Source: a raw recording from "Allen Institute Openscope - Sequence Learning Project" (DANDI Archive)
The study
Head-fixed mice on a running wheel passively watch three 2 s natural movie clips (A, B, C; greyscale footage of mice and their surroundings) while four visual cortical areas are imaged, each at two depths. Random-order sessions come before and after training sessions in which A-B-C repeats for 50 min, followed by 20 min of random order.

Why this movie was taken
It is one of many recordings in the collection, not chosen for its content, and may be uneventful. Awake male mouse 683238 (101 days; Cux2-CreERT2;Camk2a-tTA;Ai93) has one earlier training session on record; this is repeats 400-410 of 500, 40 min in. Two-photon imaging of V1, 169 µm deep; GCaMP6f in upper-layer excitatory neurons brightens when a cell fires. Left: fluorescence. Right: dF/F against each pixel's median in this clip, 0% black to +47% white, so steady brightness does not show. Speckle is noise. Pixels 1.18 µm; 142 frames, about 0.42 s each, over 59.32 s. Four raw frames are averaged per frame, with smoothing, so brief events are blurred. A starts at -1.2 s, B at 0.8 s, C at 2.8 s, then a new clip every 2 s without gaps. Running speed is 0 cm/s throughout. Motion-corrected by the authors.

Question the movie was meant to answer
Which cells, if any, change brightness, when, and is there any relation to the clips or their order?

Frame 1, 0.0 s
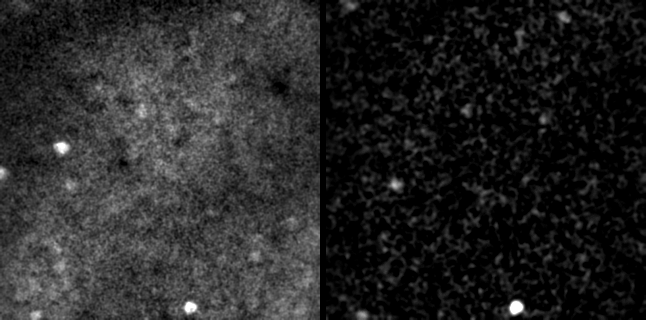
This is a patch of upper-layer primary visual cortex in an awake, motionless mouse. Its excitatory neurons receive visual drive relayed through the thalamus, together with local and feedback input. When one fires, calcium enters through voltage-gated channels and GCaMP6f brightens, then decays over several hundred milliseconds, so each flash reports recent spiking, probably a burst when it is this strong. In other work, upper-layer V1 neurons respond sparsely and selectively to natural movies. The experiment asks whether particular cells follow clips A, B or C, and whether 40 min of the same order has left them responding to the sequence itself.

At this moment, 1.2 s into A, the population is mostly quiet. One neuron near the lower edge is strongly active, bright in fluorescence and far above its own median. A few others, including a dim cell at mid-height on the left, are modestly raised. By contrast, the brightest cell on the left barely registers in dF/F, so it is near its usual level; high indicator content or sustained calcium could explain that. The diffuse glow between cells is probably neuropil, and the dark gaps may be vessels. One frame cannot link the active cell to A; it must recur every 6 s.

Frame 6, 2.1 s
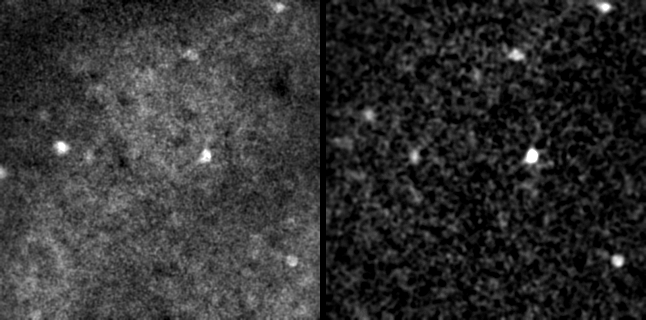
Activity has passed from one small set of neurons to another, as expected if different cells are driven by different moments of the clips. The lower-edge cell lost most of its signal within 0.4 s, so its firing had nearly stopped and GCaMP6f was decaying as calcium was cleared; a weaker second rise at the switch to B suggests a few more spikes. Late in A, a cell near the dark gap at upper right flashed briefly, with two weaker cells at lower left.

The population was then nearly silent about 0.5 s into B, with only the cell at the top right edge beginning to rise, so the switch of clip evoked no obvious population burst. By 0.9 s into B that cell was strongly active (over +80%) with another at upper centre; both are now fading while a central neuron fires strongly and a lower-right cell joins. This staggering suggests tuning to features within B, though spontaneous firing fits equally well until repeats are seen. The diffuse dF/F has also risen by about 5%, perhaps from activity in neuropil axons and dendrites. The steadily bright left cell remains near its usual level.

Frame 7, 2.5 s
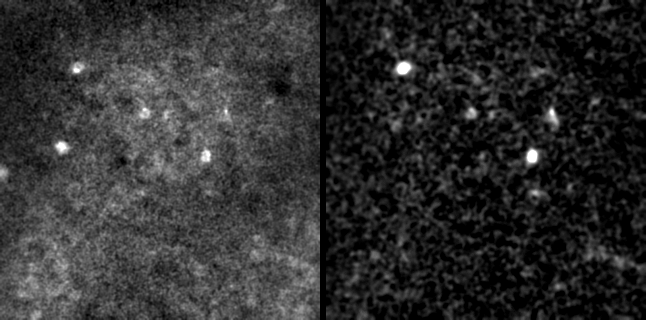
Late in B, about 1.7 s after its onset, the active group has turned over again. A neuron at upper left, indistinguishable from background 0.4 s ago, is now strongly bright, so it has just fired, probably a burst. The top-right, upper-centre and lower-right cells have dropped back near their medians. The lower-right cell was visible only briefly, which suggests a few spikes followed by rapid calcium clearance.

The central neuron still saturates the dF/F scale while looking slightly dimmer in fluorescence. It either kept firing or started from a larger calcium load that is still decaying. Two weaker signals have appeared, in a cell between these two and in a tapered structure to the right, possibly a soma edge with a dendrite crossing the plane.

Active cells lie scattered among silent ones, as expected in mouse V1, where neighbouring neurons often differ in tuning. Whether the upper-left cell follows late B, or anticipates C, needs a repeat near 8.5 s.

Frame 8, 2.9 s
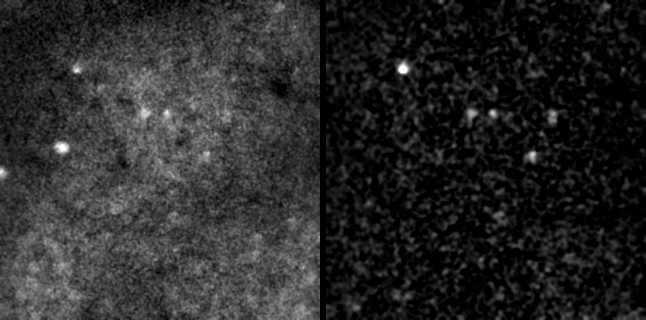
The late-B activity is now winding down, with calcium clearance outpacing new entry in most of the active cells. The central neuron has fallen from saturating dF/F to a modest signal in 0.4 s. This favours the second reading in the last note: it had probably largely stopped firing, and GCaMP6f was still reporting its earlier calcium load. The upper-left neuron is also dimmer in fluorescence but still saturates dF/F, as expected for a cell that fired more recently. The tapered structure has faded too.

Two neighbours in the upper centre differ. One holds a weak, steady signal, perhaps from a few continuing spikes, while the small cell beside it has risen from barely detectable to clear, so it probably fired in this interval.

Clip C began only about 0.1 s ago. Given V1's response latency and the indicator's rise time, this late riser more likely reflects the end of B, or spontaneous firing, than C itself.

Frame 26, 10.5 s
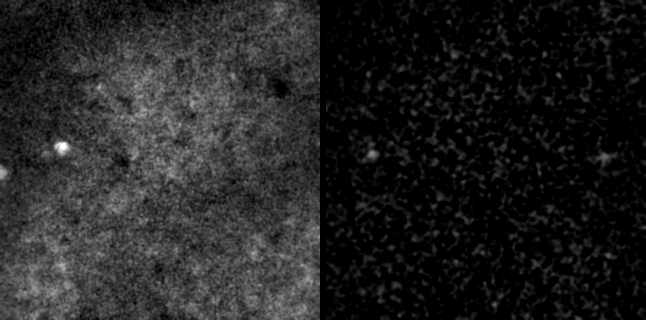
The network now shows its first clear reproducibility: much of the B group fires again one 6 s cycle later, in the same order. In the second B, the top-right-edge cell is strong by 0.8 s with the upper-centre cell; the central neuron and the lower-right cell rise by 1.2 s; then at 1.6 s the central neuron peaks and the upper-left neuron fires strongly. The upper-left burst therefore belongs to late B, as expected from the first pass, and only its decaying calcium reaches into C.

The clips on either side also left traces. An upper-right neuron fired hard 0.6-1.0 s into the first C and again, more weakly, 0.9 s into the second. Late in both C clips a right-hand neuron and a dim cell beside the steadily bright one were raised, the second time faintly. In A, a lower-centre cell fired just after onset, and the cell near the upper-right dark gap fired late again, but the lower-edge neuron stayed silent.

This fits feature-tuned input with spike output that varies between trials. Two passes are weak evidence for any single cell, but coincidence is unlikely for so many in the same order. A fixed order still cannot separate clip tuning from learned sequence.

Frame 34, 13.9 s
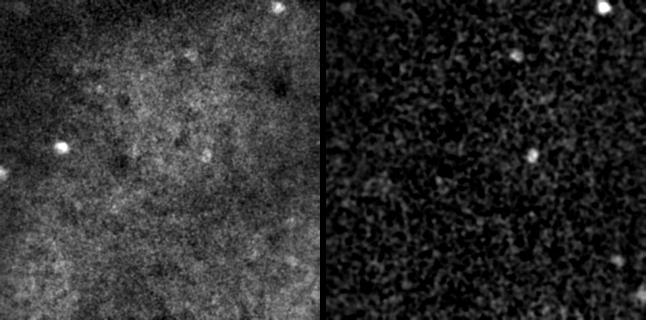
The network is now replaying much of its earlier activity at matching points in the clips, so clip-locked visual drive is more likely than spontaneous firing for these cells. By 1.0 s into A the lower-edge neuron fires strongly, as at 1.2 s into the first A, and has nearly cleared its calcium by 1.8 s. The cell near the upper-right dark gap again brightens late in A. A lower-right neuron responds strongly with them, though it did not stand out in the first A, so its spike output probably varies between passes.

B then recruits its own group in its earlier order: top-right-edge and upper-centre cells by 0.7 s, then the central neuron and another lower-right cell by 1.1 s. This second lower-right cell lies close to the A-active one, so neighbours differ in preference. Diffuse dF/F rises again too, perhaps from clip-driven neuropil or stray screen light. Still, the fixed order cannot separate clip tuning from learned sequence.

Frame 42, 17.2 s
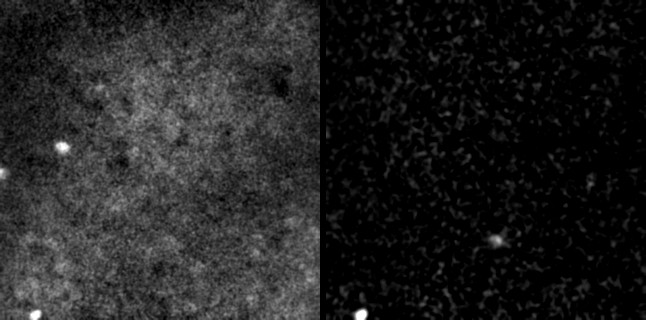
The B-linked group finishes a third pass, and C then recruits other cells. The central neuron fires hardest about 1.5 s into B, close to its first-pass timing. The upper-left neuron and the cell between it and the central neuron follow 1.9 s into B, at about +34% and +25%, so late-B drive has now recurred in the upper-left cell on all three passes, with variable strength. By 0.3 s into C only residual calcium remains. At 0.8 s into C the upper-right neuron is active again, its third consecutive C. The lower-right cell that fires in A is strongly active with it, so its drive is not confined to A. Both have faded by 1.2 s, when a neuron above the centre fires, consistent with brief drive by successive features.

A neuron at the lower-left border behaves differently: it fires from late B into C, nearly returns to baseline, then is active again at A onset and brighter 0.4 s later. Its B firing began well before the switch to C. Its second episode coincides with A onset and, at this time resolution, could precede A or answer it. Broad tuning, anticipation or spontaneous bursting all fit. A lower-centre signal also appears early in A with a blurred halo, perhaps a soma partly outside the plane; it was active near A onset in the last two passes too. Diffuse activity has fallen since B.

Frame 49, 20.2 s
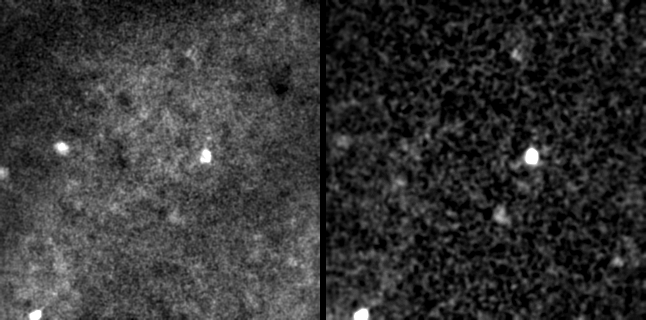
The cortex runs through A and into B with largely the same cells in the same order, a fourth pass that strengthens the case for clip-locked drive. The cell near the upper-right dark gap begins to brighten about 0.9 s into A and peaks at 1.7 s. The lower-edge neuron and the A-active lower-right cell are bright at 1.3 s, and the first has almost cleared its calcium 0.4 s later. In B, the top-right-edge and upper-centre cells lead by 1.0 s and are fading as the central neuron fires hard at 1.4 s. The B-linked lower-right cell is only faint, so its response size probably varies. Diffuse activity rises again with B.

The lower-left border neuron falls silent by late A, stays so early in B, then saturates dF/F at 1.4 s. Late-B firing on two consecutive passes makes purely random bursting less likely; its firing at A onset still needs a repeat.

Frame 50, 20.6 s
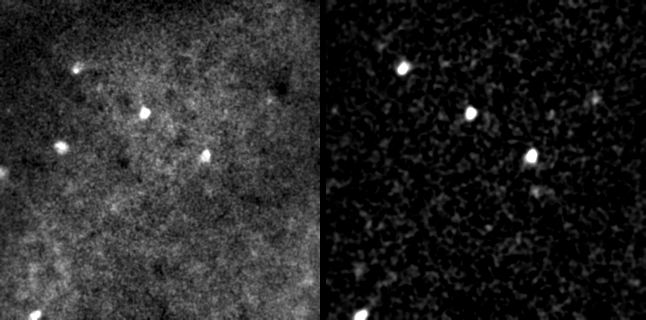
Late in B, about 1.8 s after its onset, the cortex hands activity to its late-B group. An upper-left neuron and another between it and the central neuron both go from background to saturating dF/F within 0.4 s (about +63% and +52%), so each probably fired a burst. The upper-left neuron has now fired 1.6-1.9 s into B on all four passes. The cell between was clear in the first and third passes but not the second, and has never been this strong. Clip-locked late-B drive therefore gains support, with spike output that varies from pass to pass. C is only just about to begin, so it cannot easily be the trigger, although anticipation of C remains possible.

The central neuron is dimmer in fluorescence but still saturates dF/F, probably decaying. The lower-left border neuron stays strongly active. The weak upper-centre, lower-centre and lower-right signals have cleared. Diffuse dF/F has fallen across the field from about +6% to +1%, so neuropil drive, or any screen light, changes within B rather than simply switching with the clip.

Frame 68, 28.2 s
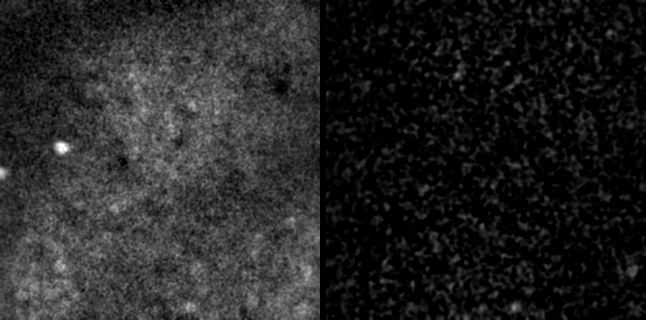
By 1.4 s into C the cortex is nearly silent after a fifth pass through A and B that repeated most of its earlier activity. In the previous C, as the late-B group cleared its calcium, the upper-right neuron fired again at 0.7 s, its fourth C in a row, with a cell left of centre. A weak, elongated lower-centre signal followed, perhaps a process. In A, the lower-edge neuron was strong from 1.2 s with a mid-left cell like the one raised in the first A, and the cell near the upper-right dark gap peaked at 1.6 s. The top-right-edge and upper-centre cells then led B at 0.9 s, with only slightly raised diffuse activity, and the central neuron followed at 1.3-1.7 s, more weakly than before.

The late-B end was thinner. The upper-left neuron barely rose and its partner stayed silent, after firing strongly on the pass before. The lower-left border neuron fired late in B for a third pass running, but was silent 0.3 s into A, so its firing at A onset was not repeated. In the present C the upper-right neuron has not fired, so its drive by C is recurrent but not obligatory, like that of the A and B cells.

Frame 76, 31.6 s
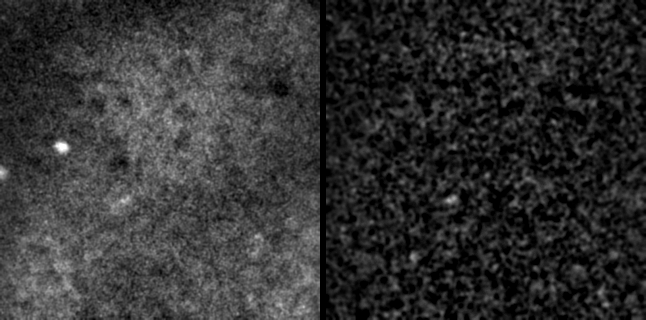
The cortex runs through A and into B with almost all of its usual clip-linked cells quiet, the clearest failure so far. The lower-edge neuron shows no visible rise 1.1 or 1.5 s into A, when it is usually bright, and the cell near the upper-right dark gap is also silent. By 0.8 s into B, the top-right-edge cell has not responded and the upper-centre cell is at most about 10% above its surroundings.

Several cells failing together suggests a shared cause, perhaps an eye movement, eye closure or lower arousal; none was measured here. A focus change is less likely, because the tissue pattern and the steadily bright cell are unchanged. Silence here also need not mean no spikes: at this kind of magnification most one- or two-spike events go undetected (PMC8060029).

Diffuse dF/F still rises by about 6% in B, as large as in the strongest earlier passes, so neuropil input may continue without strong somatic firing, or screen light may contribute. In other V1 recordings neuropil answers visual stimuli more reliably than neighbouring cell bodies (PMC5519560). Only an elongated structure left of centre and a fainter spot below it stand out, probably modest activity in a soma or process.

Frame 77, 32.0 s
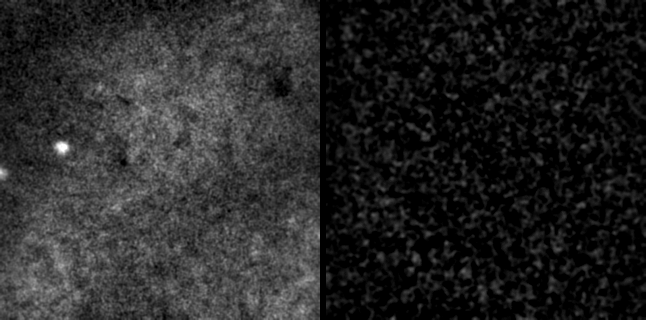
The B-linked group still does not fire 1.2 s into B, when the central neuron and its lower-right partner are usually active or rising; neither exceeds background. The early-B cells show no late response either, so this is not simply a small delay. The elongated structure left of centre and the spot below it have lost their signal within 0.4 s, compatible with a brief calcium transient in a soma or process.

Diffuse dF/F drops across the field from about +6% to +2%, earlier in B than the fall seen before, so the neuropil input has been brief rather than sustained, or screen light is changing.

The tissue itself keeps the same position and outline, and the two steadily bright cells stay near their usual levels, so a shift of the brain out of the focal plane is an unlikely reason for the silence. Weaker visual drive, through gaze or eye closure, or a lapse in arousal remains possible, and neither was measured. The central neuron often fires later than this in B, so its response on this pass is still to be tested.

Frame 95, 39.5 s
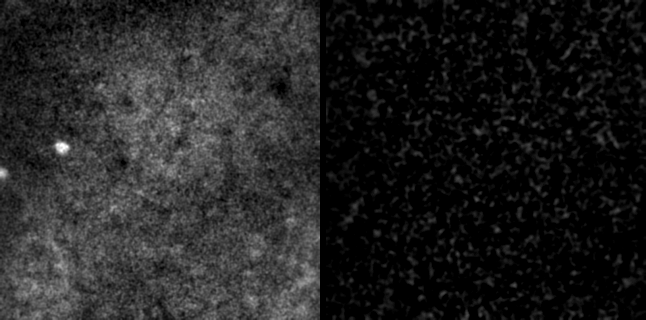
The cortex recovers its usual clip-linked activity after one largely silent pass, so the dropout was a transient lapse in drive or arousal, not lasting adaptation to the repeated sequence. Recovery began within the failed pass: the central neuron rose weakly 1.6 s into that B, about a third of its usual size. In the following C the upper-right neuron fired at 0.9 s, its usual moment, with a strong lower-centre cell; at 1.3 s the lower-edge and a lower-left neuron joined, although the lower-edge cell usually fires in A. Late in that C a weak left-right pair matched the one seen in the first C.

By 1.0 s into A, the lower-edge neuron fires strongly again and the cell near the upper-right dark gap is rising; the first has almost cleared its calcium 0.2 s into B, when a lower-left neuron is active. The top-right-edge cell then leads B at 0.6-1.1 s with a weak upper-centre response and a diffuse rise of about 3%. At 1.5 s the central neuron and the lower-right cell are strongly active as the top-right-edge cell fades. All have returned to baseline by 0.7 s into C.

The upper-left late-B neuron and its partner do not fire at all this time, and the lower-left border neuron is silent too, so late-B firing is not dependable. In the present C the upper-right neuron has not responded by 0.7 s.

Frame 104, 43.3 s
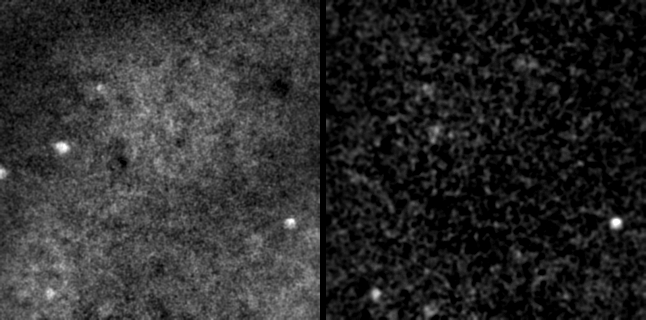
The cortex departs from its usual A sequence: the expected A cells stay quiet, and a different set fires strongly late in A. At 1.3 s into A, dF/F is almost blank, and neither the lower-edge neuron nor the cell near the upper-right dark gap responds. At 1.7 s a right-hand neuron and a lower-left cell, neither prominent before, are strongly active, with a second lower-left cell rising beside them. Their bursts therefore began in A and cannot be answers to B. An upper-left neuron, not the established late-B one, joins in the next frame, which straddles the first part of B; it could reflect the end of A or, less likely, a very early B response. It then almost clears within 0.4 s, while the right-hand one fades more slowly, probably from a larger calcium load or a few further spikes.

Around the C-to-A switch, activity was modest: a lower-left and a lower-right cell late in C, then several cells at A onset. One, at the lower-left border, is probably the neuron seen there earlier. The upper-right C cell stayed silent. Diffuse activity rises again in early B, with a faint upper-centre signal. These strong responses argue against a general loss of excitability or a loss of focus, and favour a change in what drives the cells, such as gaze.

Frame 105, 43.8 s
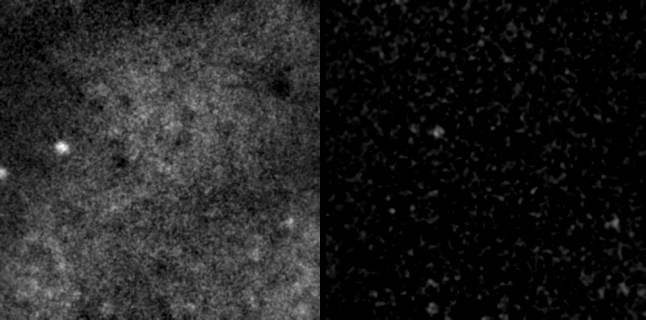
The cortex goes quiet 1.0 s into B, just when its early-B cells usually respond. The top-right-edge and upper-centre neurons show no clear rise, and the faint upper-centre signal of 0.4 s ago has gone, so it did not grow into the usual response. The late-A burst is also over: the right-hand neuron drops from saturating dF/F to a trace, and the lower-left cell clears, as expected when firing stops and calcium is pumped out within a few hundred milliseconds. Only a small cell at upper left of centre keeps a weak, roughly steady signal, perhaps from a few spikes.

Diffuse dF/F falls across the field at the same time, from about +3% to slightly below its median, much as in the failed pass near 32 s. Ebbing neuropil input or changing screen light could explain that. The tissue keeps its position and pattern, so these losses more probably reflect the end of firing than a shift in depth. The brightest left cell is a few per cent dimmer than earlier, while the other bright cell is not, so this may be a slow change in that one cell. The central neuron's later B response is still to be tested.

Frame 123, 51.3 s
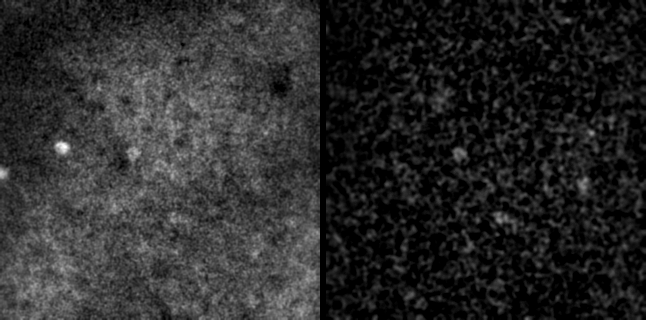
The cortex spends most of this interval quiet, with brief firing in a few cells, then becomes slightly active across the field 0.5 s into C. The central neuron did not fire in the B that was under way. Instead a lower-right neuron, different from the B-linked one, burst 1.8 s into it and was still weakly raised 1.3 s into C; it fired again, about half as strongly, 1.7 s into the next B. A lower-centre cell fired modestly 0.6 s into the first of these C clips. A lower-left edge cell, probably the border neuron, is bright 0.7 s into A.

In the next B the central neuron and its partners again show no clear response, a second consecutive failure of the B group. The upper-right C cell and the usual A cells are silent too. Now weak signals appear beside a dark gap left of centre, at lower centre and on the right, none an established C responder, although the cell beside the gap also fired in one earlier C.

Diffuse dF/F rose by about 3% early in that B but had fallen below its median by 1.3 s, when it is usually highest, and it is raised again here in C. I should therefore downgrade fixed screen light as its cause, since leakage should repeat with each clip. Varying neuropil activity fits better. The tissue pattern is unchanged, so a depth shift is unlikely to explain the missing responses.

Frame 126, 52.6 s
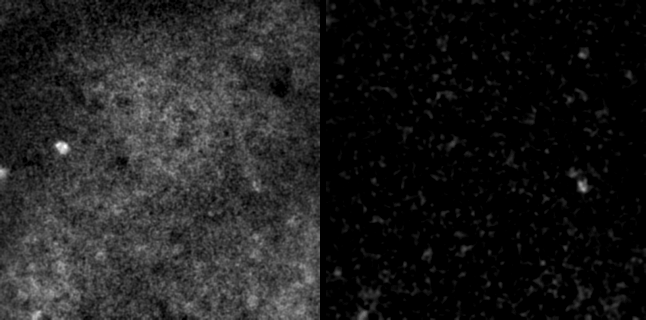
Late in C, the cortex passes activity between a few scattered neurons while the modest field-wide activity subsides. The weak signals beside the left-of-centre gap and at lower centre are gone by 0.9 s into C, so they did not build into sustained responses. At that moment a neuron above the centre saturates dF/F and an upper-left cell is moderately active, but both are near baseline 0.4 s later. This suggests one short burst each, with rapid calcium clearance; the tissue match is slightly poorer in this one frame, so a brief movement could have sharpened the flash. The cell above the centre lies about 25 µm from the one that fired 1.2 s into an earlier C, so it is a different neuron and gives no evidence of recurrence.

By 1.8 s into C, the right-hand signal that was faint at 0.5 s and then quiet is weakly active again. It is elongated and lies almost 40 µm from the right-hand neuron active in earlier C clips, so it is probably another cell or a process and adds no support for a late-C response. An upper-right cell, probably the C-linked one, is only faintly raised, and the lower-left-edge cell is weakly active. A has not yet begun, so it cannot be the trigger; anticipation remains untested.

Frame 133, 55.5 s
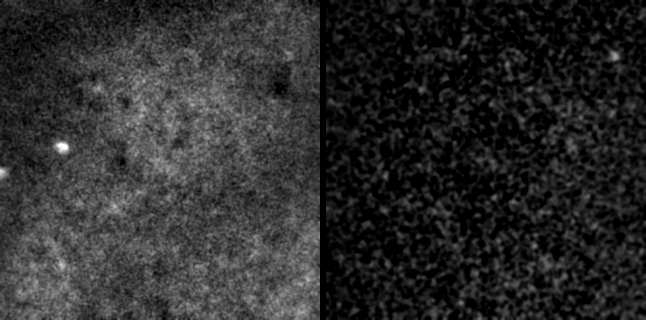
The cortex partly returns to its usual A activity, then enters B with only a weak early response. The right-hand signal of late C clears by 0.2 s into A. The lower-left edge cell brightens instead, but it was already active before the switch, so A did not start its firing. If it is the border neuron, this resembles its behaviour near 17 s, though that has not been reliable.

A lower-right neuron, probably the A-active one, rises 0.6 s into A and is strongly active by 1.1 s (about +43%), with a weaker right-edge neighbour; both have cleared by 1.9 s. It last responded in A about 36 s earlier, so its tuning has outlasted several silent passes. The lower-edge neuron and the cell near the upper-right dark gap show no clear response, so the usual A group has recovered only in part, probably because drive or spiking varies between passes.

By 0.7 s into B, an upper-right cell above the dark gap is modestly active, near the usual early-B timing, but it is not the top-right-edge neuron, and neither that cell nor the upper-centre one responds. Diffuse dF/F rises briefly at A onset and again now, perhaps through shared neuropil input.

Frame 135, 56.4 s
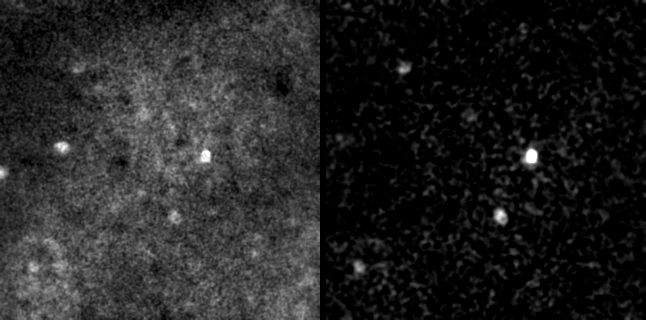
The cortex recovers its mid-to-late B activity after two passes in which this response was missing. A neuron just right of centre, the established central B neuron, is at background 0.7 s into B, clearly active at 1.2 s (about +32%) and far above its median at 1.6 s (about +72%). That stepwise rise suggests firing that continued or intensified over about 0.8 s, and it matches the timing and size of its earlier strong responses, so clip-locked but unreliable drive remains the best reading.

A lower-centre cell follows the same course more weakly, perhaps driven by the same features. By 1.6 s the upper-left late-B neuron and a lower-left cell have joined modestly. The upper-right cell had already cleared by 1.2 s, preserving an early-to-late turnover, although the usual early-B cells did not take part.

Diffuse dF/F falls from about +3% to its median as these somata brighten, so the field-wide signal and local spiking are partly separable. The tissue pattern and position are unchanged, so the recovery is more likely a return of drive than a return of focus.

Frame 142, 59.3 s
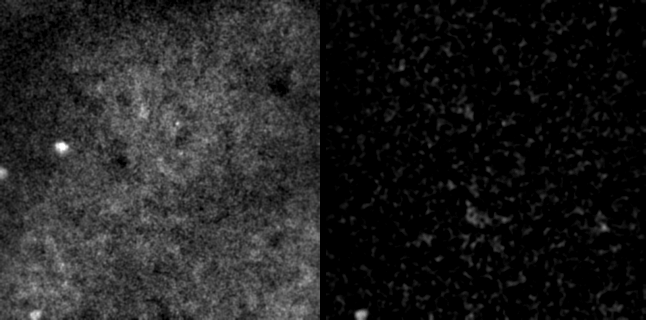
The cortex ends its late-B activity and then draws only a few cells through C. At the B-to-C switch, the late-B partner between the upper-left and central neurons fires, reaching about +54%, with the upper-left neuron still active; this is too early to be answering C, and it is where both fired in earlier passes. The central neuron fades. The partner is gone 0.4 s later. The lower-centre cell falls to baseline for one frame, then is active again at 0.4-0.8 s into C. Other strong transients here also lose most of their signal within one frame, and the tissue did not move, so two short bursts with rapid calcium clearance explain this more simply than a depth shift.

A different lower-centre cell fires at 0.8-1.3 s into C; it also fired near that point in the C at 33.7 s. A right-hand neuron at 1.7 s matches the late-C cell in place and timing. The upper-right C neuron stays silent. As A begins, diffuse activity rises briefly, and the lower-left border neuron is clearly active by 0.5 s, its behaviour near 17 s.

Overall, about a dozen cells favour particular moments of A, B or C, unreliably. One upper-right cell fired in five of ten C clips, so C has a recurring responder too. Learned sequence stays untestable in a fixed order.

